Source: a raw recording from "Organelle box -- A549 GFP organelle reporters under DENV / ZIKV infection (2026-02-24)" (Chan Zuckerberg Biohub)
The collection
Live A549 human lung adenocarcinoma cells, each well carrying one GFP-tagged organelle marker, were imaged in 3D every 6 h on a spinning-disk confocal, in two uninfected wells, a Dengue-virus well and a Zika-virus well. With this marker there are 17 uninfected, 9 Dengue and 9 Zika fields; fields of one well may overlap and are not independent replicates.

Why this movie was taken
It is one uninfected control field, from well B3, and was not chosen for what it shows. Left: GFP-tagged VPS35, a marker for retromer/endosomes, as the archive's maximum projection, which may not span the cells' whole depth; gamma 0.7, and the brightest parts can saturate. Right: label-free phase of the same field, one plane, reconstructed from brightfield. No virus was added here, and no channel reports infection. There are only 4 frames, at 0, 6, 12 and 18 h after the first; cells can move, divide or detach unseen between them. Scale 0.352 µm per pixel. Contrast is fixed across the set; bleaching, drift and focus are uncorrected. Virtual-stain channels are not shown.

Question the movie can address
In uninfected cells, do the VPS35 signal, its distribution, and the cells' number and shape change over 18 h, as a baseline for the infected wells?

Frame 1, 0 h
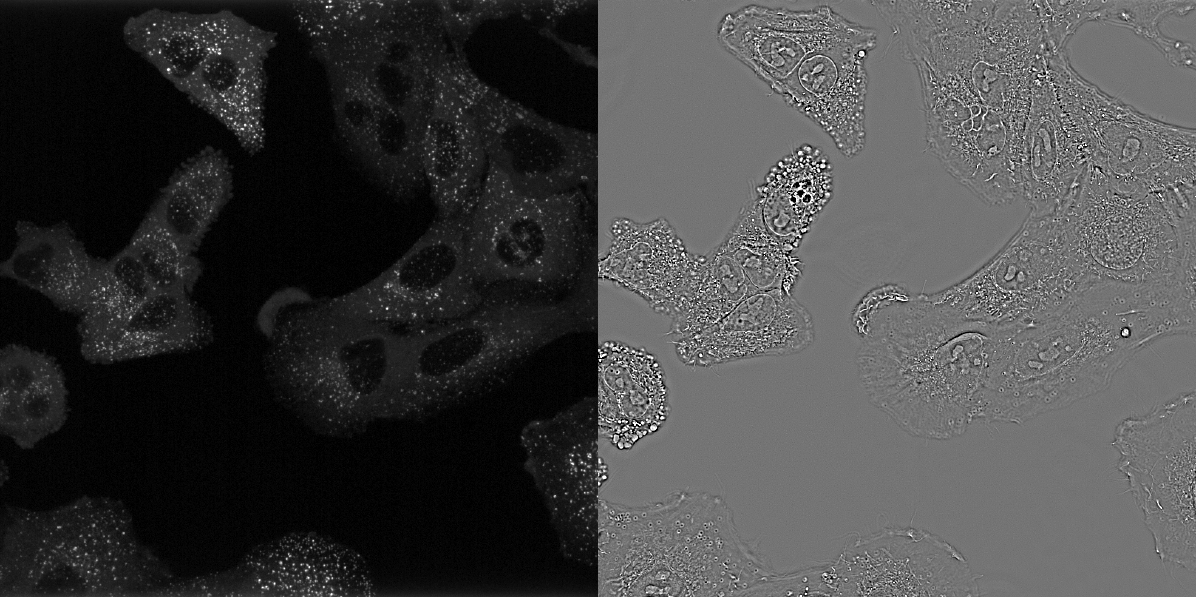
These A549 cells are sorting endosomal cargo under ordinary growth conditions, and GFP-VPS35 reports where the machinery sits. VPS35 is the scaffold of the retromer core, with VPS26 and VPS29. Work in other cells shows that Rab7 and sorting nexins recruit this complex from the cytosol to endosomes, where it helps pull receptors into tubules bound for the Golgi or plasma membrane, sparing them from lysosomal degradation.

Both pools are visible here: membrane-bound retromer as many separate puncta, and a soluble pool as haze that fills the cytoplasm and is weaker in the nuclei. Puncta gather beside the nucleus in several cells and scatter toward the edge in others; those overlying a nucleus probably lie above or below it in the projection. Cells differ in brightness, which could reflect expression, thickness or both.

The cells are subconfluent, in spread islands with free edges and room to migrate. One isolated cell seems to hold two nuclei. A rounder cell at the field border and the outermost cell of the small island are studded with small knobs that carry haze, probably membrane blebs; each still has an outlined nucleus, so neither looks dead. A crescent at one island's edge carries haze but few puncta, probably a ruffle or thin protrusion that endosomes rarely enter.

The next 18 h will test how stable retromer distribution, cell number and shape are without virus.

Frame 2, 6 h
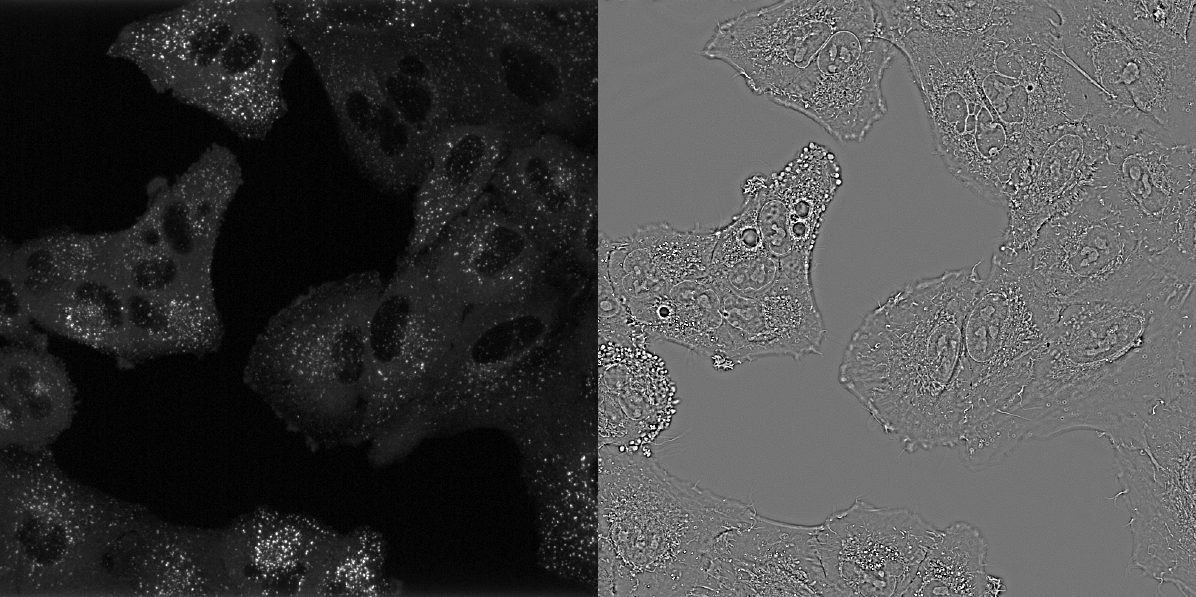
The cells have kept migrating and spreading while retromer stays on endosomes. The isolated binucleate cell now touches the large island, whose thin lamella reaches the neighbour at the lower right. The cells in the lower-left row and the small island have also closed up, probably through actin-driven protrusion and new cell-cell contacts. The edge crescent is gone, and the cell now there has a broad, ruffled front, consistent with a transient protrusion, though 6 h is too coarse to follow it.

VPS35 remains as puncta over cytosolic haze, so nothing suggests wholesale loss from membranes. Puncta are denser beside nuclei in the small island and in two bright cells at the lower border. Those two could be daughters of one cell or simply have moved into view.

Phase shows round vacuoles, the larger about 4–5 µm across, in the small island's upper cells. The outermost cell already held a cluster of smaller ones at 0 h, so they may have swollen or fused, if these are the same vacuoles. Two of them leave clear gaps in the VPS35 haze; their identity is unknown. The blebbing border cell is still attached and still blebbing, so the blebs either persist or recur without detachment.

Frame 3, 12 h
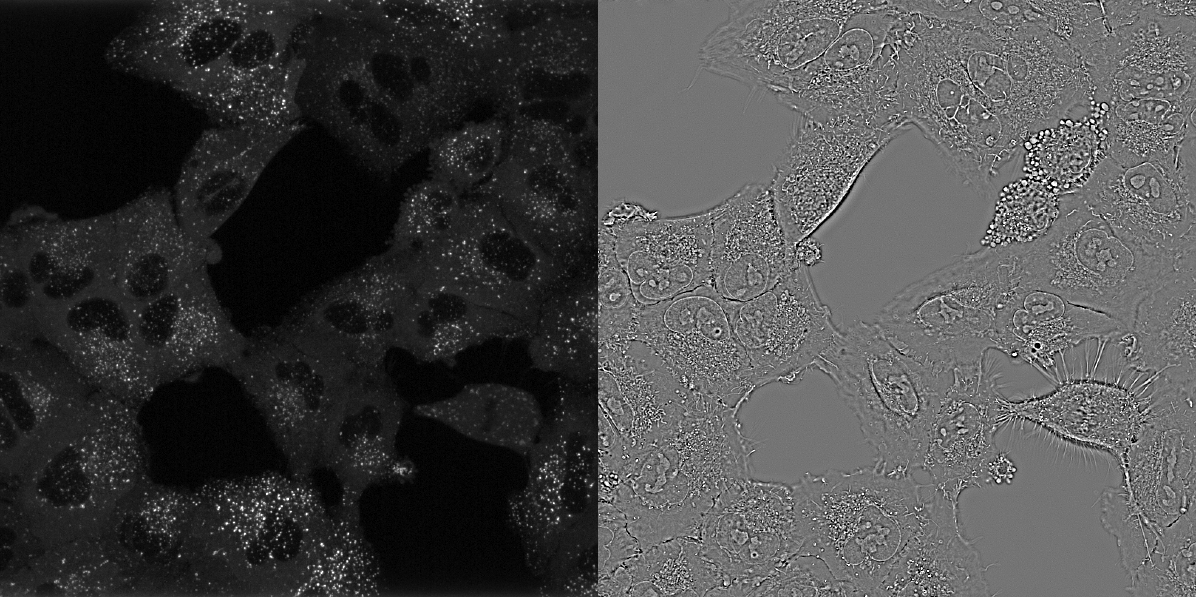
The A549 population is dividing while it closes the gaps between its islands. The narrow cell fringed with retraction fibres is most likely in metaphase: it has no outlined nucleus, VPS35 haze fills it, and only a band about 4 µm wide and 11 µm long across its middle stays dimmer, as expected of a chromosome plate after nuclear envelope breakdown. In other cells, margins retract and leave such fibres when adhesions disassemble at mitotic entry (PMC9106588). Retromer has not simply left its endosomes: dim puncta are at least as dense as in neighbours, but the brightest ones are scarce, perhaps because endosomes are smaller or dispersed.

Two small, bleb-covered neighbours in the large island, each with its own nucleus, could be respreading daughters, because blebs also occur in cytokinesis and spreading (PMC6391022); blebbing at 0 and 6 h shows that blebs alone do not prove it. More nuclei are in view, and immigration may add to division.

The small island, the binucleate cell, the large island and the lower row now touch, enclosing patches of bare substrate. A cell bridges to the binucleate cell; it may be the formerly vacuolated one, whose large vacuoles are no longer evident.

Elsewhere retromer remains punctate, often beside the nucleus, and the brightest lower cells remain bright, with puncta more widely spread. The blebbing border cell is no longer recognisable, and flattened cells occupy its place; it may have spread rather than detached.

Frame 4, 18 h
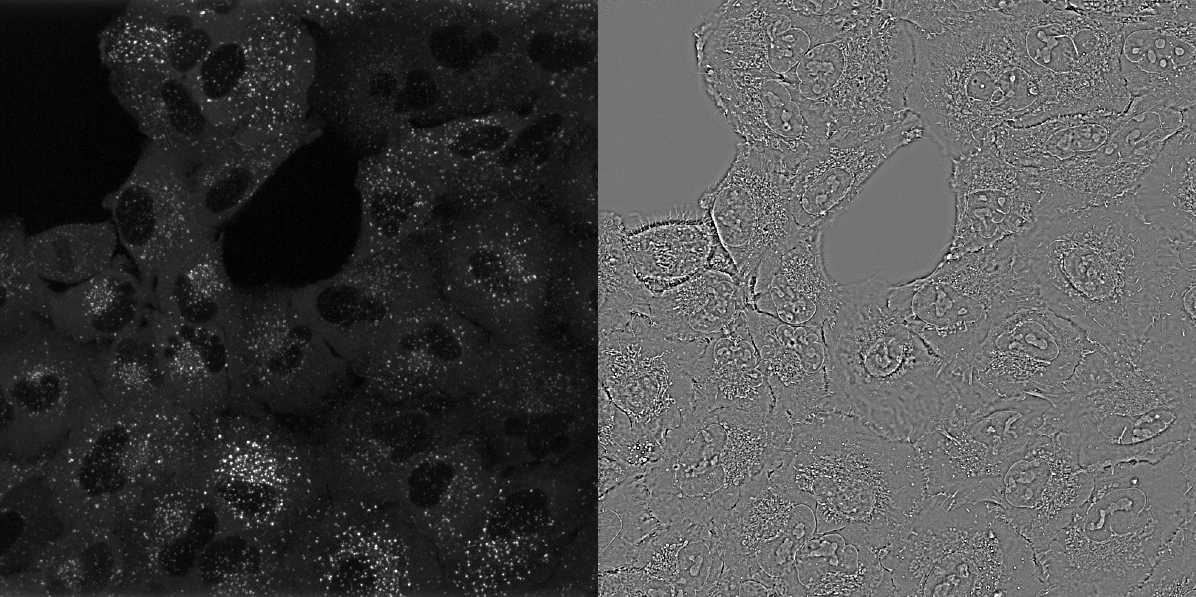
The A549 cells have nearly completed a continuous sheet and are still dividing: the lower gaps are covered, leaving one enclosed hole and the open margin at upper left. Cells entering the former gaps have dim haze and sparse puncta, as expected of thin, spread cytoplasm.

A compact cell at the left margin, fringed with short retraction fibres, repeats the 12 h pattern. It lacks an outlined nucleus, and a dim band about 4 µm wide crosses its VPS35 haze, so it is probably a second cell in metaphase. Its many puncta are dim, with almost none of the bright ones seen in neighbours. The 12 h metaphase cell is no longer recognisable and flattened cells cover its place, as expected if it divided and respread, though its daughters cannot be identified. Division therefore contributes to the further rise in nuclei, and immigration may add to it.

Flattened cells now occupy the place of the bleb-covered pair, which favours transient blebbing over death, if these are the same cells.

Elsewhere retromer stays punctate. In probably the same bright lower cell, puncta again form a dense cap beside the nucleus, as in a bright cell there at 6 h, after a looser spread at 12 h. Placement may thus fluctuate, perhaps through dynein-driven transport or changes in cell spreading. Uninfected retromer therefore varies in placement from cell to cell without general loss from endosomes, so perinuclear clustering alone would not indicate infection.

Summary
Retromer sorts cargo at endosomes, and VPS35 is its scaffold. GFP-VPS35 appears throughout as endosomal puncta over a soluble cytosolic haze that is weaker in interphase nuclei. At 0 h, the A549 cells formed separate spread islands, with puncta scattered in some cells and gathered beside the nucleus in others; two cells were blebbing. By 6 h, cells had extended across gaps and made new contacts, while some cells of the small island held vacuoles 4–5 µm across. By 12 h, the islands had joined around patches of bare substrate. One cell fringed with retraction fibres was most likely in metaphase, and a blebbing pair may have been respreading daughters. By 18 h, a nearly continuous sheet had formed, leaving one enclosed hole and an open margin, and a second probable metaphase cell was present. Division, migration and spreading probably all contributed. Retromer stayed punctate throughout, though the two probable mitotic cells had mostly dim puncta.

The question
Partly answered. Cell coverage and shape clearly change: cells cover about 51, 65, 74 and 88% of the field at 0, 6, 12 and 18 h, and islands become a near-confluent, flattened sheet. Visible nuclei roughly double, from about 18 to 35 counted by eye; division is evidently under way, but its share relative to immigration is unknown. VPS35 shows no overall gain or loss of signal: mean GFP within the cells stays within about 10%, and puncta number 73–76 per 1000 µm² of cell area in all four frames. Two other uninfected fields, one from the same well and one from another, fill in similarly with similarly steady puncta density. Distribution varies between cells, and clusters beside nuclei stand out more in some cells at 18 h, though 0 and 6 h already contain examples. Projection, thickness, focus and unmeasured bleaching limit claims about abundance. Infected wells should therefore be compared at matched cell density and time, with mitotic cells set aside; a few control fields cannot define the normal range.

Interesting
1. The compact, fibre-fringed cells at 12 and 18 h are probably in metaphase: no nucleus is outlined, and a dim plate-like band about 4 µm wide crosses the haze. Dim puncta are as dense as in neighbours, but bright ones are about five to ten times scarcer. Endosomes may fragment, disperse or shed retromer in mitosis, or cell thickness may blur them; a similar cell in another control field kept bright puncta, so the loss is not general. Confidence in metaphase is high, in the retromer change low; a DNA label, 3D stacks and 5-min intervals would decide.

2. The outermost cell of the small island held small vacuoles at 0 h, larger ones were present there and in its neighbourhood at 6 h, and none as large is evident there at 12 h. They could be macropinosomes or swollen endolysosomes that fused and then shrank, or their cells may have moved. Confidence in their identity is low; fluorescent dextran, LAMP1 and Rab7 labels, with faster imaging, would test it.

3. One bright cell gathers VPS35 into a juxtanuclear cap at 18 h; probably the same cell had one at 6 h and a looser cluster at 12 h. This could reflect dynein-driven transport, changes in spreading or crowding, or overexpression-related endosome clustering. The cap is clear but its cause is not, and the cell's identity over time is only probable. Measuring radial puncta distribution against density and GFP level, with a Golgi or centrosome marker and dynein inhibition, would separate these.

